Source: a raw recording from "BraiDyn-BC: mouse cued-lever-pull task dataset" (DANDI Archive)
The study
An open collection pairing wide-field calcium imaging of mouse neocortex with behavioural measurements while 25 water-restricted, head-fixed mice learned over 15 sessions to pull a lever after a tone for water. Resting-state and sensory-stimulation recordings were also made.

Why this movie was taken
It is one of the awake resting recordings, made after the day 15 task session with the animal satiated; no tones or rewards, lever free to pull. Female VGluT1-Cre::Ai162 mouse, 149 days old, with GCaMP6s in excitatory neurons, imaged through the intact skull; the signal is population activity, not single cells. Olfactory bulbs at top, visual cortex at bottom, left hemisphere on the left. Left panel: blue-excited fluorescence, fixed contrast. Right panel: blue minus violet dF/F, which reduces blood-flow signals (some remain on vessels), relative to each pixel's 25th percentile in the clip, -7.8% (black) to +34.0% (white); brighter = more active. 199 frames over 59.4 s, about 0.3 s apart, each averaging 9 raw frames, so faster changes are blurred. It is an excerpt, not chosen for its content. Scale not recorded. Logged: lever pull at 57.8 s; no licks; load-sensor body movement above the session average at about 40-42 s and from 54 s, below it otherwise.

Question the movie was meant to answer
How does activity across the dorsal cortex vary at rest, and how, if at all, does it relate to spontaneous movement?

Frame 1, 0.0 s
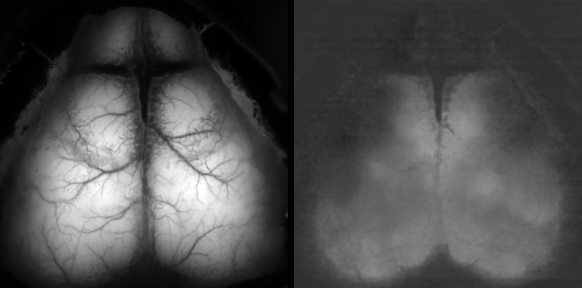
The excitatory neurons of the dorsal neocortex are being read out together here: GCaMP6s in VGluT1-expressing cells brightens as spiking and synaptic drive raise calcium, so each spot sums many cell bodies and a dense neuropil, weighted toward the upper layers. Both hemispheres are in view, from frontal motor areas behind the olfactory bulbs, through somatosensory and retrosplenial cortex, to visual cortex. Callosal fibres and shared thalamic and neuromodulatory input normally keep mirror-image areas in step, and in other awake mice even small movements raise activity widely. The recording asks how this activity wanders without a task, in a sated, head-fixed animal that can still shift its body and pull the lever, and whether it follows movement.

At this moment the cortex is moderately active, not silent. The medial frontal areas, probably secondary motor cortex, stand 11-13% above their own low baseline on both sides of the midline, and retrosplenial and visual cortex are raised just as much. The more lateral frontal and anterior somatosensory territory sits near baseline. The pattern is largely bilateral, though a parietal patch is stronger in the right hemisphere. Body movement is logged as below average, so overt movement is an unlikely driver; internally generated fluctuation or unmeasured whisking or facial movement could explain it. The dark branching lines are surface vessels, where residual blood signal remains.

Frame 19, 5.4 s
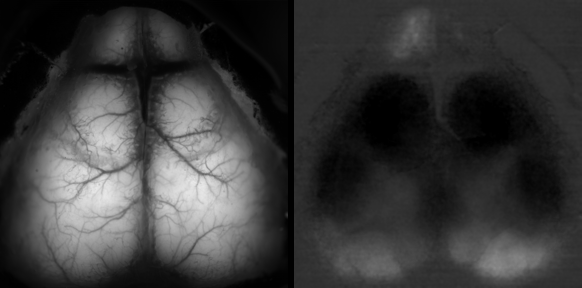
The excitatory network passes through a rapid sequence of bilateral activity patterns within five seconds, then loses most of its frontal and lateral drive. At 0.3 s visual cortex is already the most active region, about 17% above baseline, while lateral frontal neurons dip below theirs. Lateral frontal and somatosensory territory, probably including mouth and whisker areas, then joins medial frontal cortex by 0.9 s. This frontal-lateral drive sags at 1.2 and 2.1 s and recovers in between, so it waxes and wanes rather than fading smoothly. As anterolateral frontal drive weakens, medial parietal and visual areas rise at 3.6 s. By 5.4 s frontal and lateral somatosensory neurons have dropped below their 25th-percentile baseline, while visual cortex stays active, more strongly on the right.

This mirror-image switching fits callosal and shared thalamic or neuromodulatory coupling. The final fall probably reflects synchronous withdrawal of spiking, smoothed by GCaMP6s decay, though residual blood signal could contribute. Body movement is logged below average throughout, so gross movement does not explain the sequence; whisking, orofacial movement or an arousal shift might.

The left olfactory bulb brightens from 3.6-3.9 s and peaks near 4.8 s, largely without the right, possibly as mitral and tufted cells respond to sniffing or odour.

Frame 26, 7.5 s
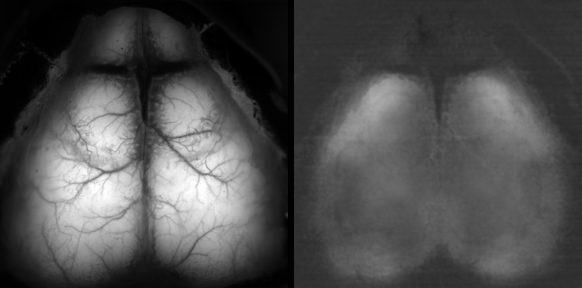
The frontal excitatory network rebounds from its trough, collapses twice more and then recruits most of the dorsal cortex. By 5.7-6.0 s anterolateral frontal areas, probably including orofacial motor cortex, have recovered on both sides, with lateral and parietal cortex partly following. At 6.3 s nearly the whole cortex is low again, except right visual cortex. At 6.6 s the frontal bands return alone, and at 6.9 s almost everything is low once more. Frontal activity surges at 7.2 s, then by 7.5 s the rise reaches parietal, medial and posterior areas, a front-to-back order. Visual cortex, the most active region at 5.4 s, strengthens briefly on the right at 6.0 s and fades by 6.9 s; the left olfactory bulb signal is lost by 6.3 s.

Troughs at 5.4, 6.3 and 6.9 s, 0.6-0.9 s apart, show fast synchronous waxing and waning, but three do not establish a rhythm and 0.3 s averages barely resolve one. In other awake mice wide-field GCaMP6 lacks the regular delta-band peak seen under anaesthesia (PMC5648115). Long-range corticocortical connections or thalamic drive could carry the spread. The falls are quick for GCaMP6s decay, so residual blood signal may deepen them. Body movement stays below average and no licks are logged, but subtle facial movement remains possible.

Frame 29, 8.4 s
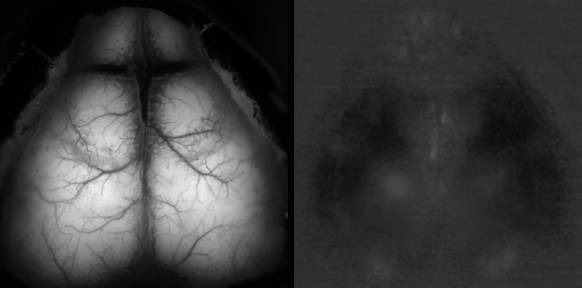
The excitatory network shuts down from the front backwards, ending the recruitment that peaked at 7.5 s. By 7.8 s medial frontal neurons have already lost most of their drive, while anterolateral frontal cortex, probably orofacial, stays active and a parietal patch persists, more on the left. That patch may be trunk or hindlimb somatosensory cortex, or posterior parietal cortex. By 8.1 s most frontal territory is near or below baseline, leaving lateral, parietal and visual remnants. By 8.4 s lateral frontal and lateral somatosensory areas are below baseline on both sides, and only weak left parietal and faint posterior signals persist.

This is another slide toward a cortex-wide low, slower than the dips at 6.3 and 6.9 s, so the lows recur at irregular intervals. Alternating recurrent excitation and withdrawal of cortical or thalamic drive probably produces them. The fall again seems fast for GCaMP6s, so residual blood signal may contribute; the midline streaks probably mark vessels. Body movement remains below average, giving no sign of a gross motor cause.

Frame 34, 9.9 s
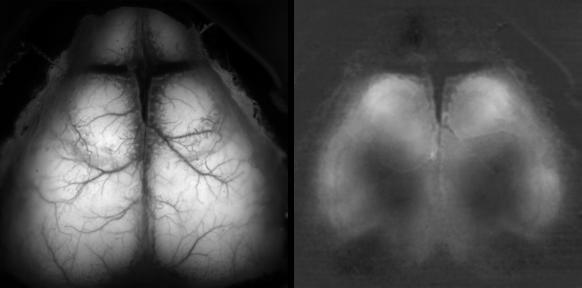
The excitatory network goes from a medial-only pattern through a near-global trough to strong recruitment of frontal and lateral cortex. At 8.7 s, medial frontal and probable retrosplenial neurons brighten along the midline while lateral frontal and somatosensory populations fall further; by 9.0 s the midline activity has gone too. Anterolateral frontal cortex, probably secondary motor, then switches on in both hemispheres by 9.3 s, with lateral patches, stronger on the right, that are probably whisker or secondary somatosensory cortex. After a slight dip at 9.6 s, both surge by 9.9 s into a frontal-lateral belt, while central somatosensory-parietal and visual areas stay near or below baseline.

The midline and lateral populations are briefly opposed here, as if driven by separate inputs. The near-simultaneous frontal and lateral onset suggests long-range corticocortical loops or shared thalamic drive rather than a travelling front. The low phase deepens until 9.0 s, more than two seconds after the last trough at 6.9 s, so the spacing is irregular. Body movement remains below average, though whisking or orofacial movement could contribute.

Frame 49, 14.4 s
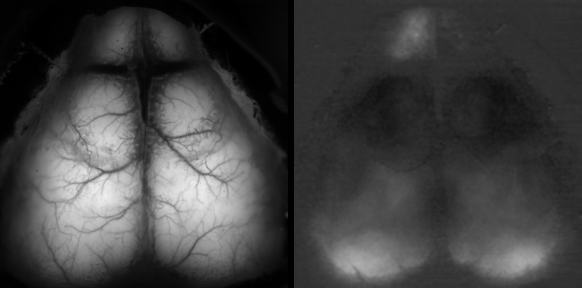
The excitatory network holds a long, widespread active phase, shifts its weight from front to back, then shuts off frontally while visual cortex stays on. By 10.8 s the central somatosensory-parietal hole has filled. Parietal patches follow at 11.1-11.4 s, stronger on the right, and at 12.0 s the right one persists while lateral visual cortex lights up, mainly on the left, so the hemispheres briefly uncouple. At 12.3 and 13.2 s medial frontal, midline retrosplenial and lateral somatosensory populations stand out together above the general activity. By 13.8 s nearly all dorsal cortex is active, with the left olfactory bulb. By 14.4 s frontal and anterior somatosensory populations are below baseline, the midline is low, and both visual cortices are bright.

This repeats the 5.4 s state, left bulb included, suggesting a recurring network configuration. The bulb's pairing with it may reflect respiration or arousal; one-sided nasal airflow could explain the asymmetry, but neither was measured. No global trough interrupts the four seconds from 9.9 to 13.8 s, so the rapid lows seen earlier are not a constant cycle. The abrupt frontal fall again may include residual blood signal. Body movement remains below average.

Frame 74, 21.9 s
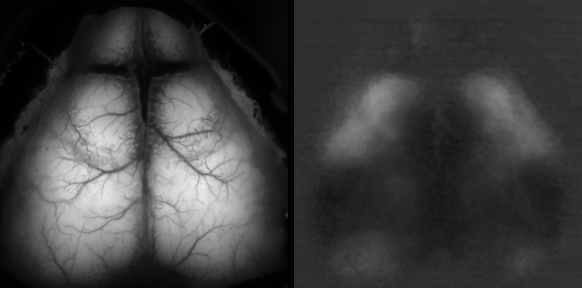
The excitatory network falls into a deep, near-global low, then rebuilds through contrasting bilateral networks. By 15.6 s visual cortex and the left olfactory bulb have lost most of their signal and nearly all neocortex lies below baseline; this probably reflects widespread withdrawal of excitatory drive, perhaps deepened by residual blood signal. Parietal and visual neurons rebound first, to about 9% at 16.2 s, but fade within 0.6 s; anterolateral frontal neurons recover weakly by 16.8 s.

At 18.0 s medial frontal cortex and lateral somatosensory patches, probably whisker-related, are active together while central somatosensory-parietal and visual areas stay low. The retrosplenial midline is then only at baseline and joins by 18.6 s. The midline part resembles the cingulate-retrosplenial default-mode-like network of awake rats (PMC3220684), and its pairing with lateral cortex qualifies the 9.9 s note: midline and lateral populations are not simply opposed. By 19.5 s the lateral patches are low, and anterolateral frontal and visual areas have taken over. Activity broadens at 20.1 s, with the lateral patches back, then contracts by 21.9 s to a frontal-to-anterolateral strip, probably orofacial motor and somatosensory cortex.

Body movement stays below average; unmeasured facial movement could contribute to the final strip.

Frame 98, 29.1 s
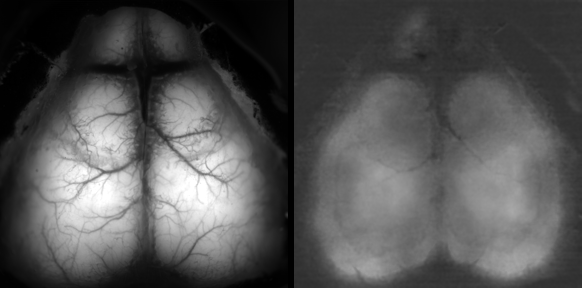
The excitatory network alternates between frontal-lateral patterns, then recruits nearly the whole dorsal cortex. At 23.1 s medial frontal neurons and the lateral ends of the earlier strip stay active while central somatosensory-parietal and visual populations fall well below baseline, deepest on the right. Most of the cortex except visual areas rebounds by 24.3 s, then activity narrows by 25.5 s to medial frontal and lateral-to-posterolateral patches, stronger on the right. This partly repeats the 18.0 s pattern, without clear retrosplenial involvement. Visual cortex revives briefly at 26.1 s, and by 27.9 s only weak, asymmetric somatosensory-parietal activity remains.

By 29.1 s both hemispheres are active, parietal and visual cortex most strongly, and blue-excited fluorescence rises there too. Such breadth probably reflects shared thalamic or neuromodulatory drive; with body movement below average, an arousal shift or unmeasured facial movement is possible.

The left olfactory bulb is faintly active from 26.1 s to about 28.5 s. It appears with the visual revival but outlasts it, so its pairing with the visual-active state is looser than I suggested at 14.4 s.

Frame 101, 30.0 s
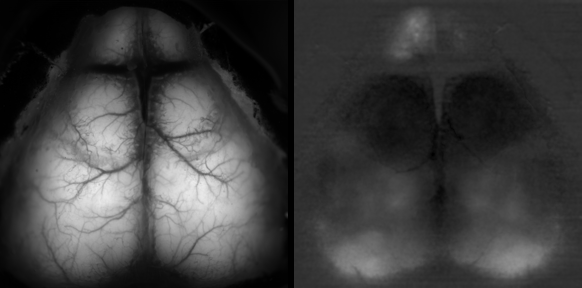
The excitatory network shuts down from front to back, ending the broad recruitment of 29.1 s in under a second. Medial frontal neurons lose drive first. At 29.4 s lateral somatosensory, parietal and visual populations are still active, and by 29.7 s small parietal patches outlast the fading lateral cortex. By 30.0 s both frontal lobes are well below baseline, the parietal patches are weak and visual cortex stays bright on both sides.

This is the third sampled return to the state of 5.4 and 14.4 s, and, as at 14.4 s, it follows widespread activity. That suggests a preferred exit from global activation, probably with frontal excitation withdrawn while visual thalamocortical or recurrent drive persists. Blue-excited fluorescence falls too, but residual blood signal may deepen the frontal trough.

The left olfactory bulb brightens by 29.4 s, before the frontal trough, with only a faint right-sided signal by 30.0 s. Its link with this state is therefore recurrent, though not exclusive. Body movement remains below average.

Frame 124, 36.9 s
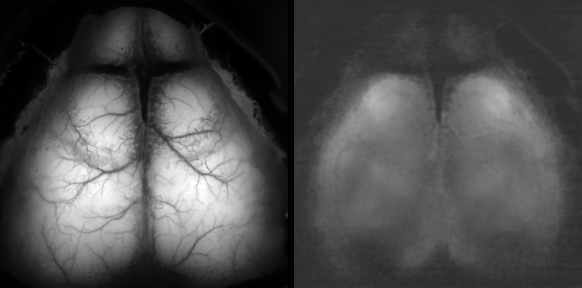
The excitatory network swings between opposing bilateral configurations, passing through two cortex-wide lows of similar depth. At 30.6-30.9 s frontal and lateral somatosensory neurons reach the deepest trough so far while visual cortex stays faintly on. By 31.2 s anterolateral frontal neurons are active again, and by 31.5 s most of the cortex has joined. Frontal drive is lost again by 32.1 s, visual cortex remaining bright and parietal cortex joining at 32.4 s. At 33.6 s nearly all neocortex is below baseline, with medial frontal and retrosplenial cortex relatively spared.

Recovery begins in frontal and midline networks: within one frame, at 33.9 s, frontal, retrosplenial and lateral somatosensory patches appear together while central somatosensory-parietal and visual areas stay low. This is the clearest return of the 18.0-18.6 s pattern, probably bound by long-range corticocortical and shared thalamic input. Activity fills most of the cortex at 34.2 s, drains to a posterior trough by 35.4 s with only weak frontal drive, and the midline-lateral pattern reappears at 35.7 s. By 36.9 s activity is broad, strongest in anterolateral frontal cortex, with visual cortex lagging. Residual blood signal may exaggerate the troughs.

The left olfactory bulb is off at 31.2 s despite active visual cortex, further loosening their pairing. Body movement remains below average, so these large switches need no gross movement, though facial movement is unmeasured.

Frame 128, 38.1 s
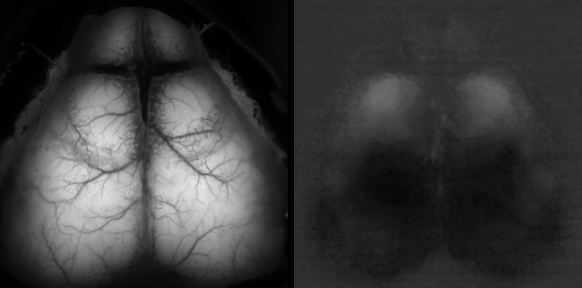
The excitatory network leaves its broad active state from the back this time, with frontal drive surviving. By 37.2 s most of the cortex has dimmed. At 37.5 s two focal pairs then stand out together: probable secondary motor cortex and lateral patches that are likely whisker-related or secondary somatosensory cortex. Their joint onset, without clear retrosplenial activity, suggests a sensorimotor loop; layer 2/3 barrel-cortex neurons in mice project densely both to whisker secondary somatosensory cortex and to whisker motor cortex (PMC5938399). Shared thalamic drive or unmeasured whisking is another possibility.

By 37.8 s the lateral patches are fading and frontal activity lies in oblique bands reaching toward the midline, while the remaining lateral and central somatosensory areas sink below baseline. At 38.1 s anterolateral frontal cortex is active on both sides, but somatosensory-parietal, retrosplenial and visual populations are in a deep trough. Blue-excited fluorescence falls there too, though residual blood signal may add to it.

This is nearly the reverse of the 30.0 s state, so visual-dominant shutdown is only one exit from broad activation. Body movement is still below average.

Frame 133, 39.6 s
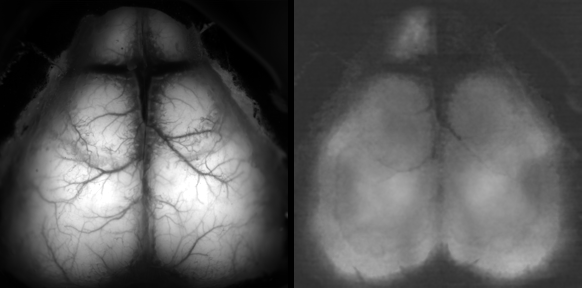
The excitatory network climbs out of its posterior trough in steps and reaches near-global activation around the time the logged body movement begins. Medial frontal, retrosplenial and, more weakly, posterolateral populations switch on together at 38.4 s, another return of the midline-led, default-mode-like pattern of 33.9 and 35.7 s. By 38.7 s this spreads diffusely into lateral cortex as retrosplenial activity fades, and by 39.0 s mainly an anterolateral frontal strip remains, probably orofacial.

Visual cortex and the left olfactory bulb join at 39.3 s. By 39.6 s nearly all dorsal cortex is active, strongest in parietal patches, probably trunk or hindlimb somatosensory or posterior parietal cortex, and in visual cortex; blue-excited fluorescence rises too.

Movement exceeds average only from about 40 s, but it is logged as 2 s averages, so small movements may already be under way; arousal or motor preparation is the alternative. The similar 29.1 s activation came without above-average movement, so this pattern does not by itself predict movement. The bulb signal again suggests sniffing, but respiration was not measured.

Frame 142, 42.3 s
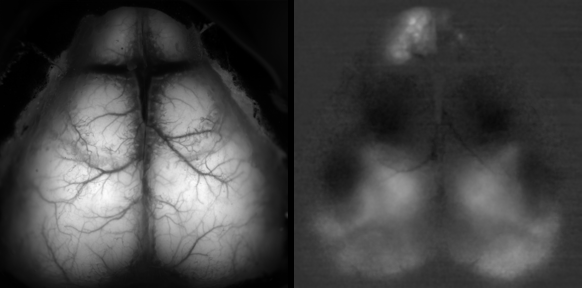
The excitatory network concentrates its drive in somatosensory-parietal and visual cortex during the logged body movement, while frontal cortex shuts down. By 40.2 s the parietal patches are about 29% above baseline on both sides, and they exceed 30% until 41.4 s, the strongest cortical activity sampled so far. They probably cover trunk and limb somatosensory cortex and adjoining posterior parietal cortex, so touch and proprioceptive feedback is a plausible driver, alongside arousal. Their fall by 42.0 s matches the end of movement within the 2 s resolution of the log and supports that link, though this is one episode.

Anterolateral frontal neurons drop below baseline from 40.8-41.4 s and medial ones by 42.0 s. Probable motor cortex therefore shows no sustained population rise with this movement; because blue-excited fluorescence there stays near its own baseline at 42.0 s, removal of the blood signal may account for much of the apparent trough. The lateral patches that paired with frontal cortex at 37.5 s are also only weakly driven, standing out as dim islands beside the surge. The frontal-low, visual-high pattern also occurred without above-average movement; the intense parietal activity is what sets this episode apart.

The left olfactory bulb brightens with the surge and stays bright after parietal cortex declines, in clustered spots that may be glomeruli, with only faint spots on the right. Its drive is therefore at least partly separate, possibly sniffing.

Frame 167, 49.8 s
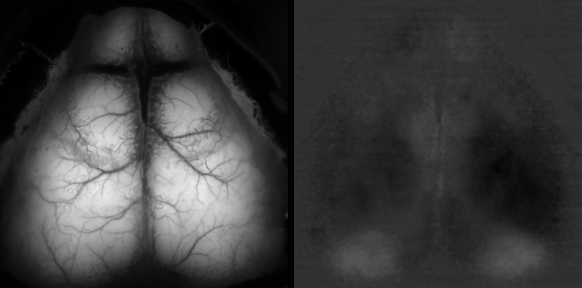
The excitatory network loses its movement-associated parietal drive and resumes cycling through lower-amplitude bilateral configurations. By 43.5 s parietal activity is much weaker, frontal populations have recovered and visual cortex dominates. The left olfactory bulb is back near baseline by 43.2 s, so its strong signal outlasted the parietal decline only briefly. By 44.7 s an anterolateral frontal strip, probably orofacial, takes over.

Medial frontal, midline retrosplenial and lateral somatosensory patches return together at 45.9 s and, more strongly, at 47.1 s, with a lull between; this default-mode-like midline pattern with lateral partners then broadens across the cortex by 47.4 s. At 48.6 s activity remains broad but the midline has dimmed and visual cortex leads, more on the left. At 49.2 s only the frontal strip is left, and by 49.8 s somatosensory-parietal cortex is in a trough, deepest on the right, while visual patches and weak medial frontal activity persist. Medial sparing distinguishes this from the earlier frontal-low, visual-high state.

With movement below average, parietal activity rebounds to about 13% at 43.8 s but never regains its 40-41 s strength, consistent with sensory feedback or arousal during movement. The cycling itself probably reflects recurrent corticocortical and thalamic interactions.

The right olfactory bulb rises slightly, to 3-4%, around 47-48 s while the left is weaker, so bulb activity is not always left-dominant.

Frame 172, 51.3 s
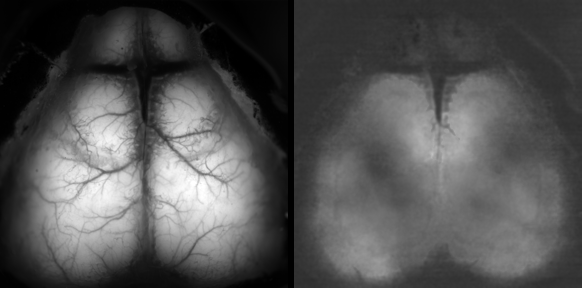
The excitatory network rebuilds from its somatosensory-parietal trough in the order medial, anterolateral, then global. At 50.1 s medial frontal and anterior midline neurons strengthen on both sides while lateral somatosensory populations fall further and visual cortex fades; without posterolateral patches, this is only part of the default-mode-like pattern. By 50.4 s the drive has moved to anterolateral frontal cortex and a lateral strip, probably orofacial. Activity fills most of the cortex at 50.7 s. Medial frontal and visual areas then strengthen, and by 51.3 s they and posterolateral cortex lead, with central somatosensory areas weakest.

Much the same order was seen at 8.7-9.9 s and 38.4-39.6 s, so medial networks may often lead the exit from a trough, probably recruiting the rest through corticocortical loops or shared thalamic drive. Residual blood signal may deepen the trough.

Body movement is below average until 54 s, so this rise has no gross movement beside it, and parietal cortex lacks the intense focus of 40-41 s. The olfactory bulbs stay low, showing that broad cortical activation does not require them.

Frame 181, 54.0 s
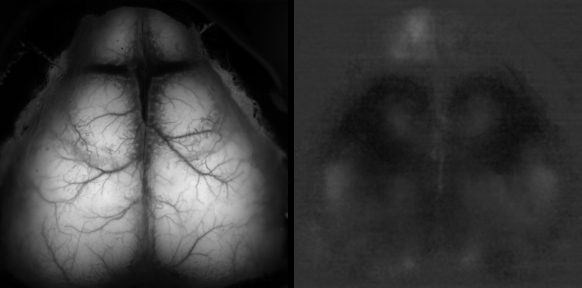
The excitatory network gathers its broad activity into two focal pairs, then shuts down almost everywhere close to when body movement exceeds average. Activity shifts to anterolateral frontal cortex at 51.6 s and evens out by 52.2 s. At 52.8 s posterior retrosplenial neurons dip, while probable secondary motor cortex and lateral somatosensory patches stay raised. Both pairs peak together at 53.1 s, at about 15-18%, repeating the 37.5 s pattern on a broader background and strengthening the case for a frontal-somatosensory loop or shared thalamic drive, though unmeasured whisking remains possible.

By 54.0 s most neocortex is below baseline, deepest in a frontal-lateral ring. Weak remnants at the former foci may be lingering activity or slow GCaMP6s decay. Blue-excited fluorescence falls too, but residual blood signal may deepen the trough.

The broad 39.6 s activation is therefore not clearly a required prelude: a trough lies close to the start of this movement, although the 2 s movement averages leave the exact onset open.

The left olfactory bulb rises from 53.4 s, again around frontal shutdown but now with visual cortex low, so sniffing or arousal may be the link.

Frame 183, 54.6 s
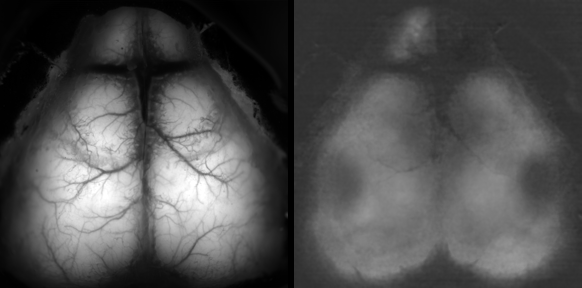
The excitatory network leaves its trough from the frontal side as body movement exceeds average. By 54.3 s anterolateral frontal neurons, probably motor and premotor, have switched on strongly in both hemispheres, while posterior cortex has barely risen. By 54.6 s activity is near-global, including anterior lateral somatosensory, parietal and visual areas, and blue-excited fluorescence rises posteriorly too. This front-to-back order could reflect a motor-related signal followed by sensory feedback and arousal, but each frame averages 0.3 s and movement is logged over 2 s, so the frontal rise cannot be placed before movement.

Medial frontal cortex stays weaker, and the lateral patches, among the last areas active at 54.0 s, now stand out as dim islands in the rising cortex, though still above baseline. If they are whisker or secondary somatosensory cortex, they may receive little of the trunk and limb input that recruits their neighbours; local inhibition or a network switch is another explanation.

Frontal cortex rises around the start of this movement, unlike its shutdown at 40.8-42.0 s, and the medial network does not clearly lead, weakening my 51.3 s suggestion. The left olfactory bulb strengthens by 54.6 s, again in clustered spots, consistent with sniffing.

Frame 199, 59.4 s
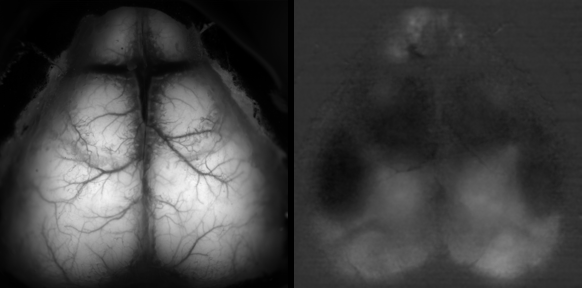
The excitatory network repeats its movement-associated configuration: somatosensory-parietal and right visual populations surge to about 28% by 55.5 s while frontal drive collapses, and blue-excited fluorescence rises parietally too. Medial and anterolateral frontal neurons are 2-4% below baseline at 57.0 s, so the frontal rise at 54.3 s was brief; this is shallower than the troughs at 30.9 and 33.6 s. This second episode strengthens the link between movement and intense parietal activity, probably through sensory feedback plus arousal. Movement-evoked blood-volume change may exaggerate the frontal trough.

Parietal activity dips to 12-14% at 57.0 s, climbs to a second peak near 58.2 s, around the lever pull, and fades by 59.4 s. The rise is on both sides and without a clear motor cortical peak at the pull, so a pull-specific response cannot be separated from ongoing movement. Movement is logged as above average to the end, but only as 2 s averages, so these swings cannot be matched to individual movements. Frontal poles rise briefly on both sides at 59.1 s.

The lateral patches stay weaker than their surroundings and fall below baseline only late, deepest on the left at the end. This fits a region poorly driven by the movement more than sustained suppression. The left olfactory bulb peaks at 56.1 s and finally fades, with weak right-sided spots.

Overall, widespread cycling occurs without gross movement; movement chiefly adds strong parietal drive, with visual cortex and the left olfactory bulb.

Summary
GCaMP6s reports the summed calcium of excitatory neurons, whose recurrent, callosal and probably thalamic and neuromodulatory connections make distant areas rise and fall together. Over 59 s the cortex moved through recurring, mostly mirror-image configurations:
- A frontal-lateral belt was active with central somatosensory-parietal and visual cortex low (9.9 s).
- Visual cortex was active while frontal cortex was low (5.4, 14.4, 30.0 s).
- A midline-led, default-mode-like set of medial frontal and retrosplenial cortex, with lateral somatosensory partners, appeared at 18.6, 33.9, 35.7, 38.4, 45.9 and 47.1 s.
- Near-global activation (29.1, 39.6 s) and near-global lows (15.6, 30.9, 33.6 s) punctuated these patterns.

Lows were spaced irregularly, from 0.6 s to several seconds, so no fixed rhythm was established. During logged movement, somatosensory-parietal cortex became intensely active while frontal cortex fell (40.2-42.0 s, again from 55.5 s). The movie ended with parietal and visual cortex moderately active and frontal and lateral areas low (59.4 s). Residual blood signal may have deepened the fast troughs, and blood correction may account for much of the frontal trough at 42.0 s.

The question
Largely answered for the variation, partly for movement. Frames at 9.9, 14.4, 30.0, 33.6 and 38.1 s show large bilateral switches with body movement below average, and frontal activity varied as much then as over the whole clip, so cycling does not require gross movement. Movement is tied mainly to parietal cortex: its 2 s averages follow the load sensor closely (r about 0.9), reaching 15-30% in all four high-movement intervals and at most about 12% in the others. Right visual cortex and the left olfactory bulb follow it too, whereas frontal cortex does not rise on average. Resting clips from two other mice show the same parietal rise with frontal fall. The broad state beforehand differed: one episode began near global activation (39.6 s), the other near a trough (54.0 s). The single lever pull, within ongoing movement, had no separable response. Two episodes, 2 s movement averages and no whisker, face or pupil measure leave cause and order unresolved.

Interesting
1. The left olfactory bulb was repeatedly active largely without the right, in clusters that may be glomeruli (39.6-42.9 s; still visible at 59.4 s), most strongly during movement. In two task recordings of this mouse on other days both bulbs rose together with similar strength, which makes fixed differences in expression or optical access unlikely. One-sided airflow with sniffing could explain it. The asymmetry is clear, its cause uncertain. Test: record respiration, block each nostril in turn and present odours.

2. Probable secondary motor and lateral patches peaked together as focal pairs (37.5, 53.1 s). The patches' position fits whisker or secondary somatosensory cortex better than auditory cortex, suggesting a sensorimotor loop or unmeasured whisking. Confidence is moderate for the pairing and the identity, low for the cause. Test: film the whiskers, map barrel and auditory cortex with touch and tones, and silence one partner.

3. Frontal cortex fell while parietal cortex surged, and the lateral patches were barely recruited (40-41, from 54.6 s), though not clearly suppressed. Selective trunk and limb feedback, a network switch or blood-volume change could explain this. Confidence is moderate for the pattern, low for the cause. Test: average many movement bouts with face video, examine the violet signal alone and record spikes in both areas.

